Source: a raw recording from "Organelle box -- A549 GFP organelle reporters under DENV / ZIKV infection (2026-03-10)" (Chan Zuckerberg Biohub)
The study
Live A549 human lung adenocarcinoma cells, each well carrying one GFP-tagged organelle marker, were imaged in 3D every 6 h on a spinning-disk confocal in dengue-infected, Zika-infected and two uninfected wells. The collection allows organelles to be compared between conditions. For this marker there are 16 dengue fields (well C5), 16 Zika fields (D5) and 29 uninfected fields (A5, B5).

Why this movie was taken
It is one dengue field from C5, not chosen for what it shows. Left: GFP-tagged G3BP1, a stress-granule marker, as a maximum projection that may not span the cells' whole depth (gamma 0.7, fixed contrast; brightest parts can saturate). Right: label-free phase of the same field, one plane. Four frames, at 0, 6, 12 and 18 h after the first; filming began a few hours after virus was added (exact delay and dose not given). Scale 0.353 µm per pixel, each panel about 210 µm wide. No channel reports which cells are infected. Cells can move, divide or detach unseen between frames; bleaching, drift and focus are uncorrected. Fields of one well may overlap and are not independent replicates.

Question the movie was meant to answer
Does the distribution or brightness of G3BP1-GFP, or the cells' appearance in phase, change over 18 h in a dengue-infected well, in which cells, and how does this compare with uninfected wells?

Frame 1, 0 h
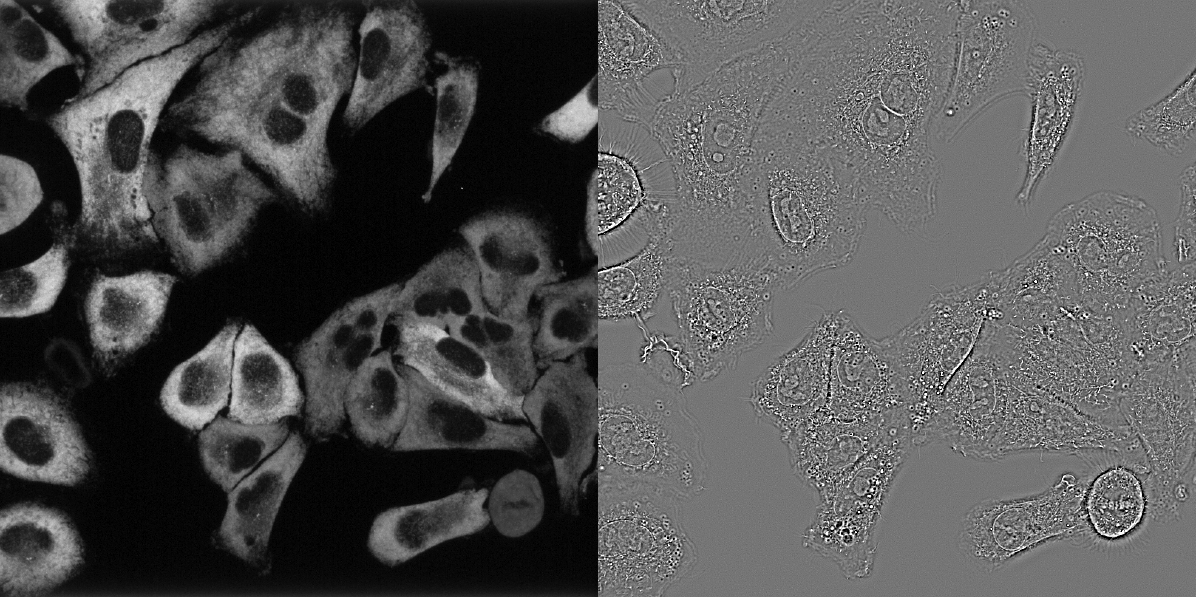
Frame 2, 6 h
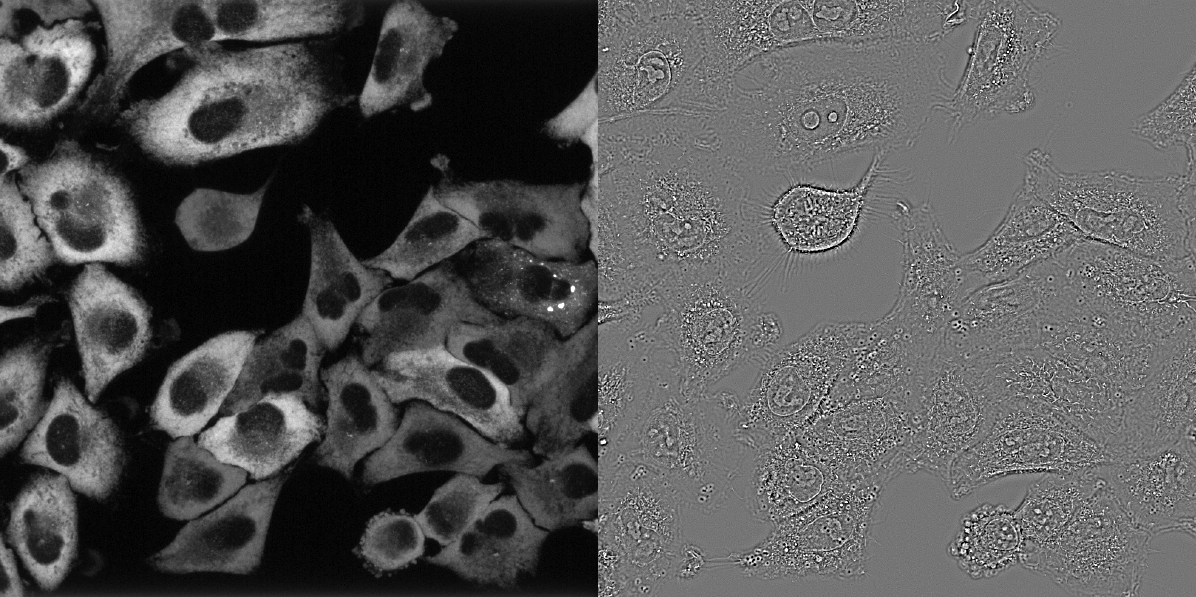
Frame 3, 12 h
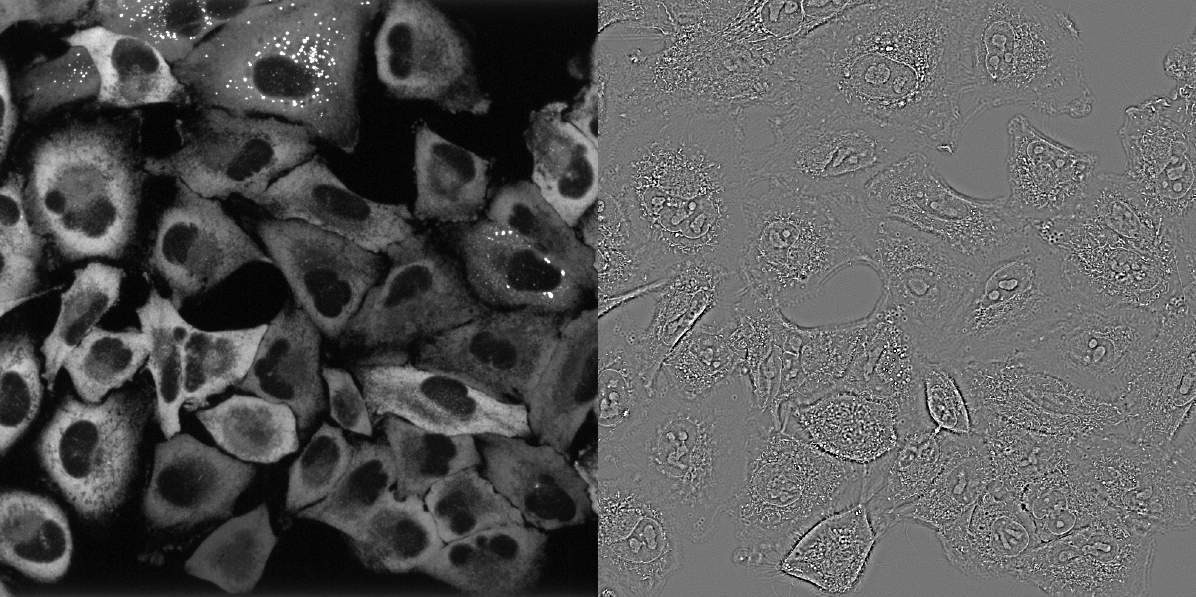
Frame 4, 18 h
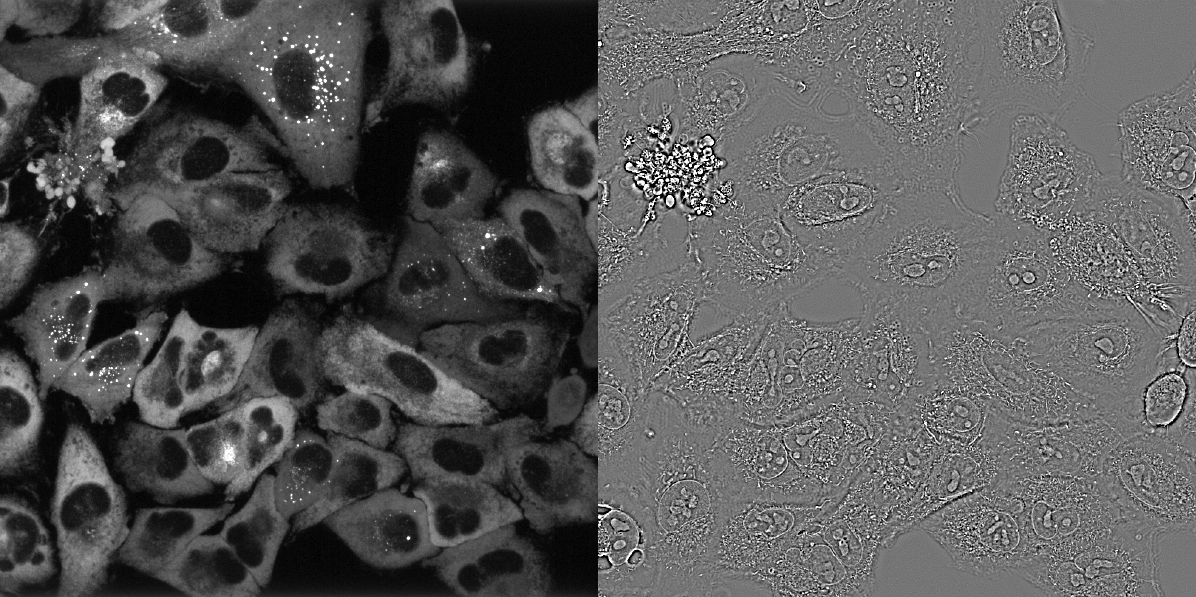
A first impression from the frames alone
A pale G3BP1 zone inside a nuclear hollow seems to become a bright mottled patch within 6 h. Seen: at 12 h a cell in this place has a nucleus curved around a hollow holding moderately bright, finely specked G3BP1. At 18 h a similar cell in the same place has a ring of dark nuclear lobes around a much brighter patch. If it is the same cell, nuclear deformation came before G3BP1 enrichment. Inference: something bulky beside the nucleus (replication membranes, centrosome and Golgi, or an aggresome) may indent it first and recruit G3BP1 later. Uninfected cells also have hollows with a pale zone, so the possible novelty is the later enrichment rather than the hollow.

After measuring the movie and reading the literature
Stress-granule protein fills a pocket beside the nucleus
In one cell of a dengue-infected well, a pocket beside the bent nucleus that was poor in the protein G3BP1 at 12 h held a bright G3BP1 patch at 18 h; such large patches were measured at 15 of 20 hand-picked sites in infected wells at 18 h and, less often, at 3 of 16 in uninfected wells.

What cannot be tested comes first: nothing in these movies marks infection, membranes, centrosome or an inert GFP, and depth is lost in the projection. The identity of the patch, and any causal part of nuclear bending, are therefore untested.

The observation itself holds in the target cell. Its nuclear hollow has half the G3BP1 of adjacent cytosol at 12 h and 1.3 times as much at 18 h, without saturation at the spots measured. Outline, neighbour and a nuclear fragment match, so it is probably one cell. The dark ring around the patch is partly nucleus and partly a granular cytoplasmic zone.

How general is it? Large bright patches were measured at 15 of 20 hand-picked sites in infected wells at 18 h, 3 of 10 at 12 h and 0 of 8 at 0 h, against 3 of 16 uninfected sites at 18 h and 1 of 7 at 12 h. The sites were not chosen blind, all dengue fields share one well, and one uninfected site was as large as the infected median, so these are not frequencies and the controls are not empty. The order is weaker than the patches. A smooth DENV_9 disc also goes from dimmer to brighter than its surround (0.79 to 1.35); a DENV_9 ring cell had risen by 12 h and did so gradually; a DENV_15 pale disc did not brighten by eye. The first reader's order, hollow then enrichment, therefore fits a few cells and is not a rule.

The best explanation, at about even odds, is a replication compartment beside the nucleus that gathers G3BP1 late. The nearest paper opened, PMC6613768, shows G3BP1 with dsRNA in fixed Zika-infected cells. PMC10754076 shows such compartments forming live, though larger than these patches. The strong rival is ordinary stress granules collecting at the centrosome: two adjoining DENV_15 cells had scattered granules at 12 h and compact patches in the same place at 18 h, with granules first. PMC13288479 describes centrosomal aggresomes in A549 cells with related viruses. Uninfected cells also have bent nuclei with G3BP1-poor zones, so the early dim zone may be normal.

The projection could place a patch above the nucleus into the hollow or merge granules from different depths. It would not readily turn a dim zone bright at one place. Sampling every 6 h could hide a granule stage.

What is left as new is a dim-then-bright order in living cells of a dengue well, in very few cells. Imaging every 20 min with ER, centrosome and inert GFP markers, followed by dsRNA and TIA-1 staining, would decide.

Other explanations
1. Ordinary stress granules gathered at the centrosome, aggresome-like: about 35%. For: two adjoining DENV_15 cells have scattered granules at 12 h and compact patches in the same place at 18 h; a Zika cell has a granule cluster in its hollow at 12 h. Here granules, not an enriched pocket, came first, which goes against the claimed order as a general one. Against: the target shows no scattered granules at 12 h, though they could have come and gone between frames.
2. Different cell at 18 h: about 5%. Against: matching outline, neighbour and fragment.
3. Projection or thickness: about 5%. A maximum projection cannot say whether the patch lies in the hollow or above or below the nucleus, and can merge granules at different depths into one patch. It does not readily explain a region going from half of to more than the adjacent cytosol.
4. Normal centrosome zone brightening with time or crowding: about 5%. For: 4 of 23 uninfected sites pass the cut. Against: uninfected median stays at 15 px at 18 h.
5. Saturation or display: excluded at the spots measured in the target; some other patches saturate.

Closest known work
Nearest: PMC6613768 (passages opened): fixed Huh7 cells with Zika; G3BP1 diffuse in mock cells, strongly co-localised with dsRNA in infected cells, and found with replication complexes. Differs: Zika, fixed, no time order in the passages read.
PMC10754076 (passages opened): live ER clusters converge into perinuclear replication compartments of 50-300 µm² in Zika infection, from 16 h; dengue also shown to replicate in them. The target words for G3BP1 and stress granules gave no hit. The patches here (median 226 px, about 28 µm²) are smaller than that range.
PMC13288479 (passages opened): WNV and Zika replication vesicles cluster at the centrosome of A549 cells as an aggresome; G3BP1 stress granules in about 30% of WNV-infected cells. Not dengue.
PMC4081823 (passages opened): G3BP1 co-localises with dengue-2 RNA in cytoplasmic puncta in fixed HuH-7 cells at 24 h.
PMC9640912 (passages opened): live dengue infection, perinuclear ER signal rises over 20 h; no G3BP1 in the passages read.
PMC12282152 (abstract only): an arterivirus recruits G3BP1 to replication sites.
Left as new: the order dim then bright at one place, in living cells of a dengue-infected well.

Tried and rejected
Five automatic passes were dropped as patch counts because they flag bright cytosol and granules; a check's printout was cut before the uninfected fields. Their strictest settings do separate conditions at 18 h but cannot say by which structure. Texture did not support mottling as a distinguishing feature: median variation within the spot was 0.11 at infected 18 h sites and 0.22 at uninfected ones, whose specks raise it. In the DENV_9 ring cell the central disc does not rise from 12 to 18 h (0.381 to 0.377) because the patch is hollow; the annulus reaches 0.635. Median GFP in cells fell over time in every infected field, cause unknown. Folders other2, other5 and other6 were on the disk unopened by me and were left unused, to respect the five-movie limit.

